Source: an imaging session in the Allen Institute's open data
# When the eye moves, the same picture recruits different cells in mouse visual cortex

A mouse is seeing eight photographs for the first time. Her job is to report when one replaces another. In the upper layers of her primary visual cortex, an excitatory neuron answers one photograph flash after flash. Then her eye jumps sideways. That neuron falls silent and another takes over, although nothing on the screen has changed.

In this session, eye position predicted the size of single responses far better than running, pupil size or time on task. The mouse also seems to have been fooled by her own eye movements. When an unchanged picture followed one, she was about four times as likely to act as if it were new. Together these observations suggest that she detected change partly by comparing successive images on the retina, with incomplete correction for where the eye was pointing.

## The circuit and the task

Layer 2/3 of primary visual cortex (V1) receives input from layer 4 and sends its output to higher visual areas. Each excitatory cell responds to a particular pattern in a small part of the retinal image, its receptive field. Responses usually weaken with repetition. This adaptation can act as a short memory, because anything different from the recent past evokes more activity.

Here 83 excitatory cells, 175 µm deep in V1 of a four-month-old female, were imaged 31 times a second with the calcium indicator GCaMP6f. The recording also captured the neuropil, the mesh of axons and dendrites between cell bodies. Its fluorescence gives a rough sum of local excitatory activity.

The mouse was head-fixed on a disc-shaped running wheel. A picture appeared for 250 ms every 750 ms and repeated an unpredictable number of times. Licking within about three quarters of a second of a change earned water, and licking too early postponed the change. Occasionally a flash was omitted. She had learned the task with other pictures, and this was her first day with these eight. Earlier work shows that novel pictures recruit more excitatory cells than familiar ones (Garrett et al., 2020, eLife).

She worked for 56 minutes, running at an average of 33 cm/s, then stopped running and responding for the last four. A short film followed the task. All measurements below come from this one session.

## 1. A few selective cells respond, in two waves

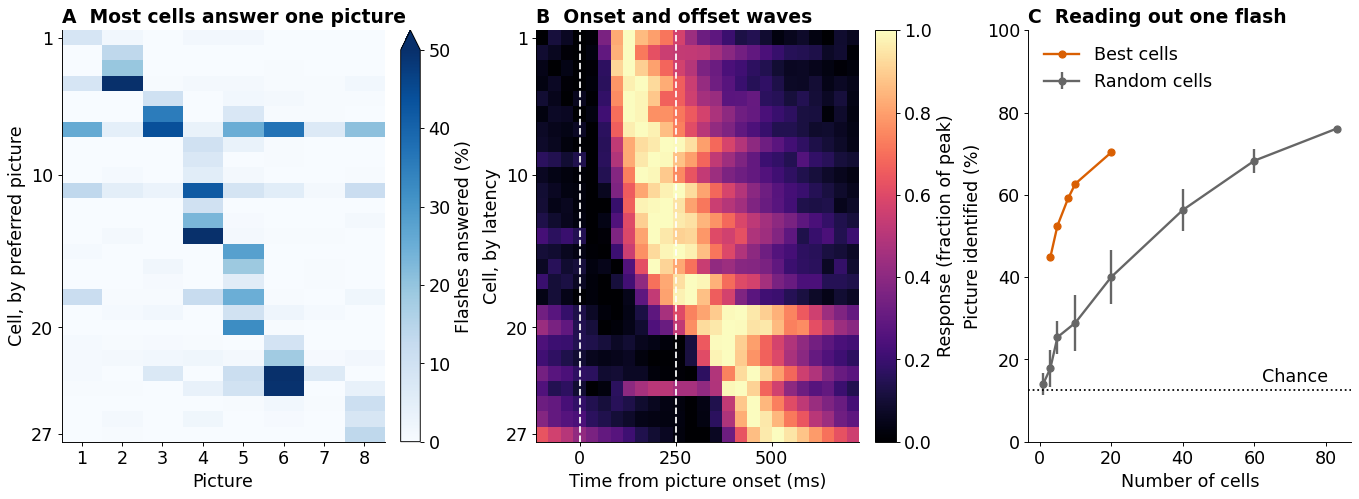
Even new pictures drove few cells strongly. The average flash evoked a clear calcium transient, a rise at least four times the noise, in 1.6 of the 83 cells. Five cells supplied about half of all this activity. Twenty-seven cells answered at least 5% of the flashes of some picture, and these are called responsive below. The boundary is soft: 46 answered at least 2%, and only nine more than a quarter.

Responsive cells were narrowly selective (panel A). The typical one answered its second-best picture about a ninth as often as its best. Some quiet cells could be driven by a different stimulus: of 21 cells with clear, repeatable responses to the film, 17 were not among the 27.

The responses came in order (panel B, where dashed lines bracket the flash). Eighteen cells followed picture onset, reaching half their peak at 75 to 190 ms, with a median of 105 ms. Two, small enough to be dendrites, rose slowly near the end of the flash. Seven waited for the picture to vanish and reached half their peak 65 to 160 ms later. These offset cells never responded when their preferred picture was omitted, so they signalled a real disappearance and were not keeping time. They probably prefer the opposite pattern of light and dark, which the return to grey briefly supplies.

Omissions evoked no special response. One cell was active during them, but it was equally active on a plain grey screen and was suppressed by pictures.

The population still identified the picture well (panel C). A linear readout, tested on flashes it had not been trained on, named the picture on 76% of single flashes, against 12.5% by chance. Ten random cells gave 29% and forty gave 56%, while the ten most informative gave 63%. Activity in the grey gap after the flash gave 42% by itself.

## 2. Eye position helps decide which cells respond

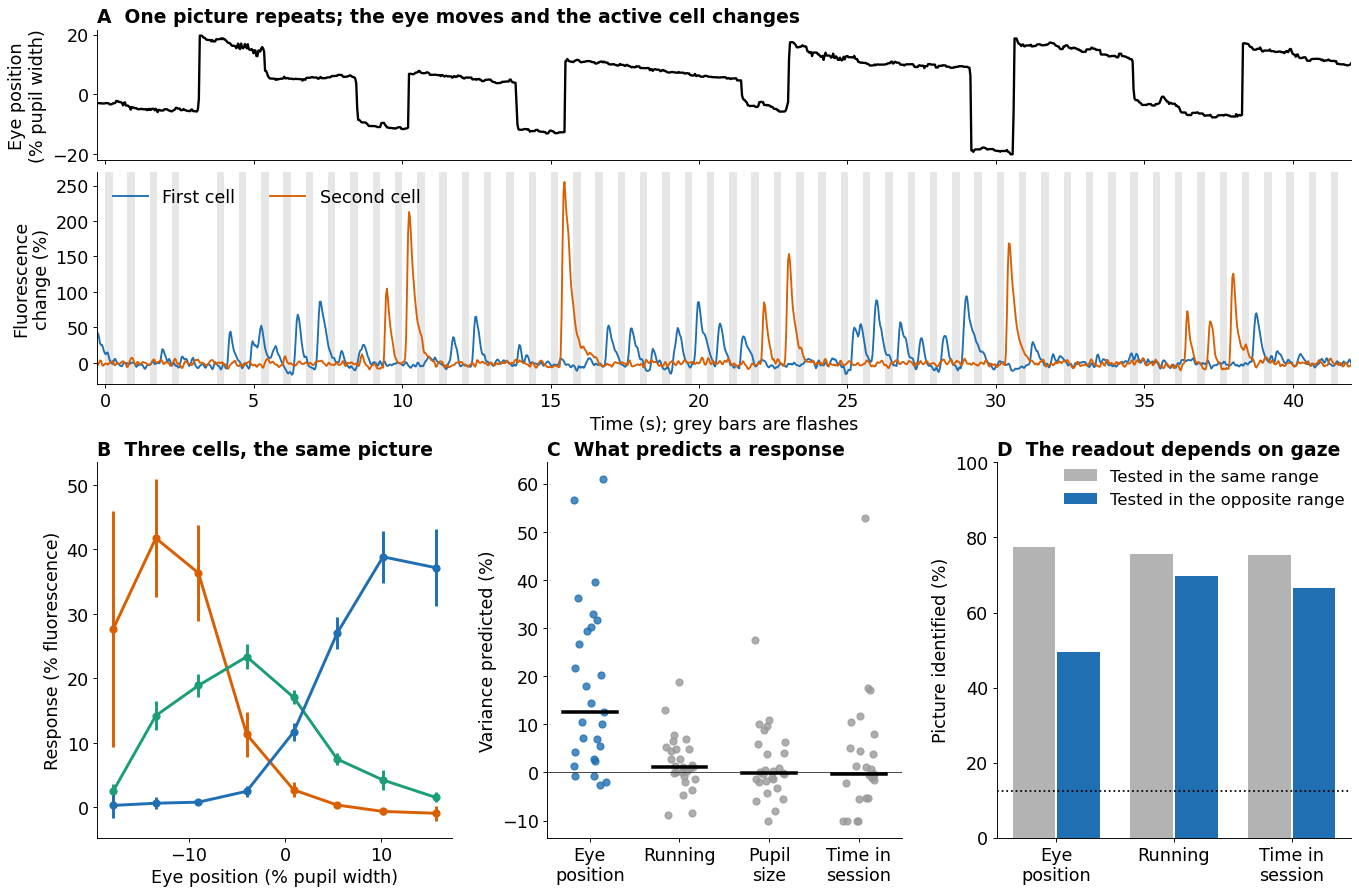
The median responsive cell answered only 18% of the flashes of its favourite picture. Part of this apparent unreliability came from the eye. The mouse made about eight saccades, or rapid eye jumps, per minute, and her eye moved mainly horizontally. A typical saccade shifted the pupil by just 16% of its own width.

That was enough to exchange one active cell for another. Panel A shows an especially clear example, in which two offset cells take turns as the eye moves during a single run of one picture. Panel B shows that these two and a third cell each answered that picture over a different range of eye positions.

The effect was widespread. In 22 of the 27 responsive cells, eye position improved the prediction of responses beyond running, pupil size, elapsed time, number of repeats and brain movement combined. In 17 cells, the response at the best horizontal position was more than three times that at the worst, measured on separate trials.

Eye position alone predicted a median 13% of the flash-to-flash variance in a cell's fluorescence response to its preferred picture, and more than 25% in nine cells (panel C, one dot per cell). For spikes inferred from the fluorescence, the median was under 10%. Running predicted a median 1%. Pupil size and elapsed time predicted almost none in the typical cell, although each mattered in a few. Most of the variance remains unexplained, and some of it is measurement noise.

Slow drift cannot account for this, because responses switched from one flash to the next. Across 227 saccades, the change expected from each cell's preferred eye position matched the change that occurred (correlation 0.53). A general shift in arousal also fits poorly, since cells preferred different positions and one saccade could raise one cell while silencing another.

The code for the pictures therefore depended on gaze (panel D). A readout trained with the eye in one outer third of its range scored 78% there, but only 50% in the opposite third. Switching between slow and fast running cost 6 percentage points. Switching between the early and late session cost 9.

The likely mechanism is geometric. A saccade slides the photograph across a cell's receptive field, bringing an effective edge into place or taking it away. Receptive fields were not mapped here, so a separate signal of eye position cannot be excluded. A preprint on marmoset V1 similarly attributes much apparent response noise to small eye movements (Ressmeyer et al., 2026, bioRxiv).

## 3. What looks like a novelty response may be a change of view

One cell looked like a perfect novelty detector. It answered 57 of the first 81 flashes of one picture, all within the first two minutes of the task. It then answered only 2 of the next 408.

But during those opening minutes the eye sat far to one side, about 2.5 standard deviations from its later average. While she worked, that picture met such an extreme eye position on only two later flashes, and one of them produced one of the cell's two late responses. The cell may have lost its stimulus without ever growing used to it. Yet it ignored a dozen flashes at a previously effective position in the final minutes, when she stood still. Gaze and novelty cannot be separated here.

Gaze was also tied to the rhythm of the task. After 67% of rewarded changes the mouse made a saccade two to five seconds later, around the time she resumed running. Of these saccades, 87% went in the same direction, and the eye then drifted slowly back. The first and the seventh flash of a picture thus tended to fall on different parts of the retina. In head-fixed mice, saccades are known to accompany attempted head turns (Zahler et al., 2021, eLife), so these may be part of setting off again.

Some real familiarisation may have occurred too. The neuropil response to repeated pictures fell from 2.3% of resting fluorescence in the first quarter of the working period to 1.4% in the last. Drowsiness is an unlikely cause, since the pupil widened by 9%. However, the number of cells answering each flash fell by only a tenth, and the focal plane appears to have drifted. The decline cannot be assigned to learning with confidence.

## 4. The mouse reacts long before she licks

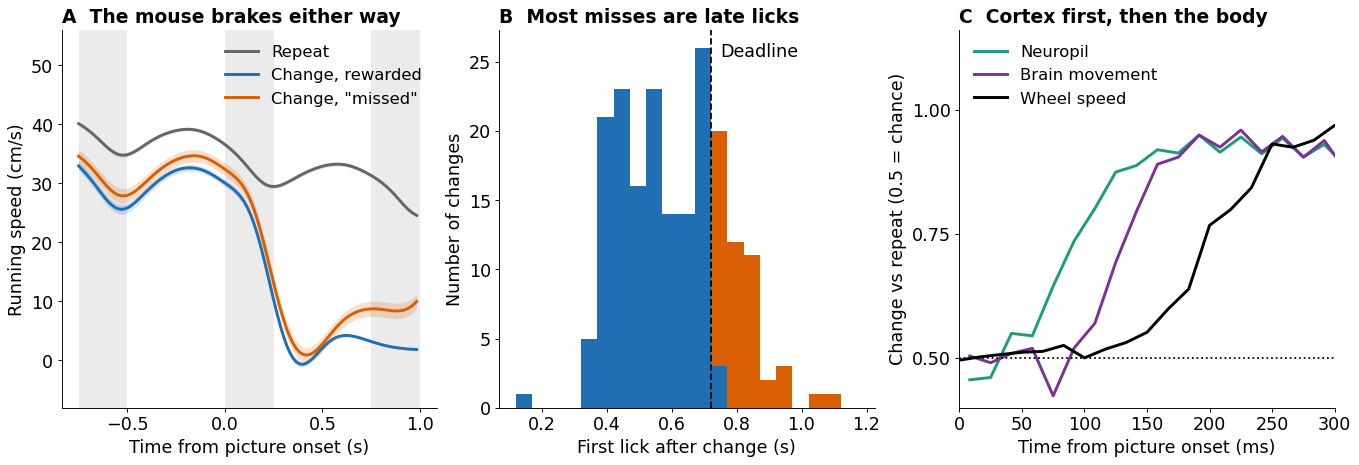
Judged by licks, the mouse caught 146 of the 203 changes shown while she was working, or 72%. Her running shows that she noticed nearly all of them. She braked, dropping below a quarter of her previous speed, after 96% of changes and only 9% of repeats (panel A). Repeats here are fifth or later flashes, when she was running and had not just licked.

She braked on 50 of the 57 changes scored as misses. On 47 of the 57 she also licked, just too late for the reward (panel B). She reached half speed at a median of 200 ms on hits and misses alike. Most misses were therefore failures to finish the action in time.

Accordingly, V1 responded almost identically in the two cases. The neuropil rose by 4.1% on hits and 3.9% on misses, a difference well within chance. Pupil size before the change did not distinguish them either.

The sequence was fast (panel C). Neuropil activity first separated changes from repeats about 75 ms after picture onset, almost as soon as it responded at all. Small movements of the brain within the skull, a sign of bodily effort, separated them by about 125 ms. Wheel speed followed at about 170 ms. The first lick came at a median of 600 ms. Occasionally the eye was quicker than the body: a saccade came about 85 ms into 5% of changes and 2% of repeats.

Only about 50 ms, one or two imaging frames, thus lay between the first measurable cortical difference and the first body movement. She also began slowing before each flash and sped up again if it was a repeat. One interpretation is that she prepared a stop for every flash and needed only a brief visual signal to complete or cancel it. The order of events allows V1 to supply that signal, but a parallel route through the midbrain could do so too.

## 5. Both the summed activity and the pattern of cells signal change

A changed picture raised neuropil fluorescence by 4.0%, about 2.4 times the response to a repeat. This one quantity ranked a change above a repeat in 93% of pairings, and about equally well at all eye positions.

Braking probably inflates these figures, since even ordinary repeats gave 2.3% when she stopped by mistake, against 1.5% when she ran on. But it cannot be the whole explanation. In the first 115 ms, before the body had moved appreciably, the neuropil already ranked 74% of pairings correctly. During the final minutes, when the mouse stood still, 17 changes evoked 2.4% against 1.3% for repeats, and the score was 78%.

The cell bodies signalled change about as well, in a different form. A readout of the 27 responsive cells on one flash alone managed only 71%. But the difference between their responses to one flash and to the one before scored 84%, and 74% when she stood still. Unlike the neuropil response, it was no larger on mistaken stops.

Single cells disagreed about change. Compared with repeats at similar eye position, speed and time in the session, nine responsive cells answered a change more strongly, seven answered it less strongly, and eleven showed no reliable difference. Four of the seven were offset cells. Three of those were also weak after mistaken stops, so stopping itself may have suppressed them. Depressing and sensitising cells are known to coexist in V1, under the control of different inhibitory neurons (Heintz et al., 2022, Nature Communications).

No convincing cell signalled change regardless of the picture. Three appeared to, brightening on 59% of changes across all eight pictures. But they also brightened on mistaken stops, never did so when the mouse stood still, and were mirrored by cells that dimmed. Braking was almost certainly shifting them through the focal plane.

The probable source of the larger summed response is that a new picture uses inputs that have not recently been active and so have not adapted. Summing over many such inputs would reveal that something changed, whichever cells the current gaze happened to favour.

## 6. A pause or a saccade can pass for a change

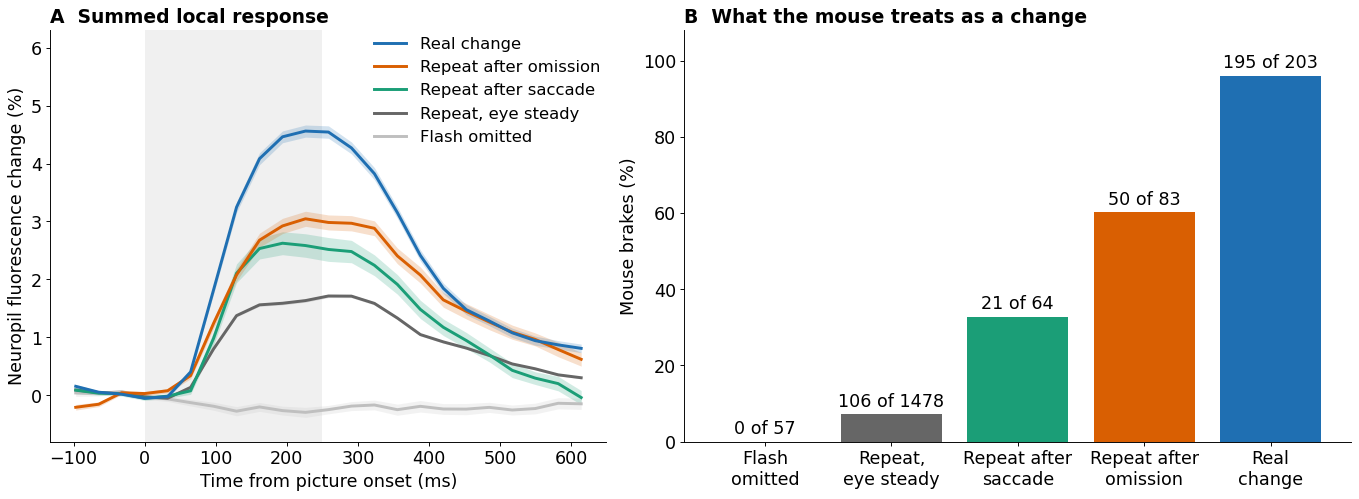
If the mouse relies on fresh, unadapted input, anything that refreshes the input should mislead her. The session contains two natural tests.

The first is an omitted flash, which gives the circuit extra time to recover. The omission itself did not make her brake (0 of 57 cases). But when the same picture returned, the neuropil response was 2.7%, compared with 1.6% for an ordinary repeat with the eye steady. She braked on 60% of these returns, against 7% of ordinary repeats. This pattern of errors is known in this task, and a model with depressing synapses reproduces it (Hu et al., 2021, PLoS Computational Biology).

The second test is a saccade, which delivers an old picture to a new part of the retina. When a saccade fell in the 750 ms before a repeat, the neuropil response was 2.5%. The mouse braked on 21 of 64 such flashes, or 33%. Repeats matched for running speed and time since the last lick gave 8%. Mistaken licks rose in step, from 12% to 42%.

The timing argues against general restlessness. A saccade one flash earlier had no effect on braking (4%, against 5% for matched repeats). The stops were also locked to the picture, with a spread under 100 ms, compared with about 240 ms when timed from the saccade.

The retinal shift need not be the only cause, however. Saccades raised the neuropil by about 1% even on a plain grey screen, and mouse V1 is known to receive a non-visual saccade signal from the thalamus (Miura and Scanziani, 2022, Nature).

Across the five conditions in the figure, neuropil response and braking rose in the same order. Three results limit a simple threshold account. First, saccades and omissions gave similar neuropil responses but quite different error rates, so she may partly discount her own eye movements. Second, the enlargement was smaller on flashes without a stop: 2.3% after omissions and 1.8% after saccades, against 1.5% for ordinary repeats. Some of it may therefore follow from the movement. Third, among ordinary repeats of a given picture, the earliest part of the neuropil response did not predict which would trigger a stop. This small patch of cortex reflects the conditions that mislead her, but it does not reveal each decision.

## What this suggests about the circuit

On this first day with new pictures, layer 2/3 offered two ways to notice a change. A small set of selective cells indicated which picture was present, in a form that depended strongly on gaze, and their pattern shifted when the picture did. The summed local activity indicated that the input was fresh, wherever the eye rested.

Either signal would work on unfamiliar pictures at once, and a saccade disturbed both. Her errors after a pause favour the summed signal, which a pause enlarges without moving the picture. The cost is that a pause or an eye movement can resemble a change in the world. This account remains a hypothesis drawn from correlations in one animal. It predicts that shifting a repeated picture by the size of one saccade, while the eye is still, would exchange the active cells and make the mouse brake.

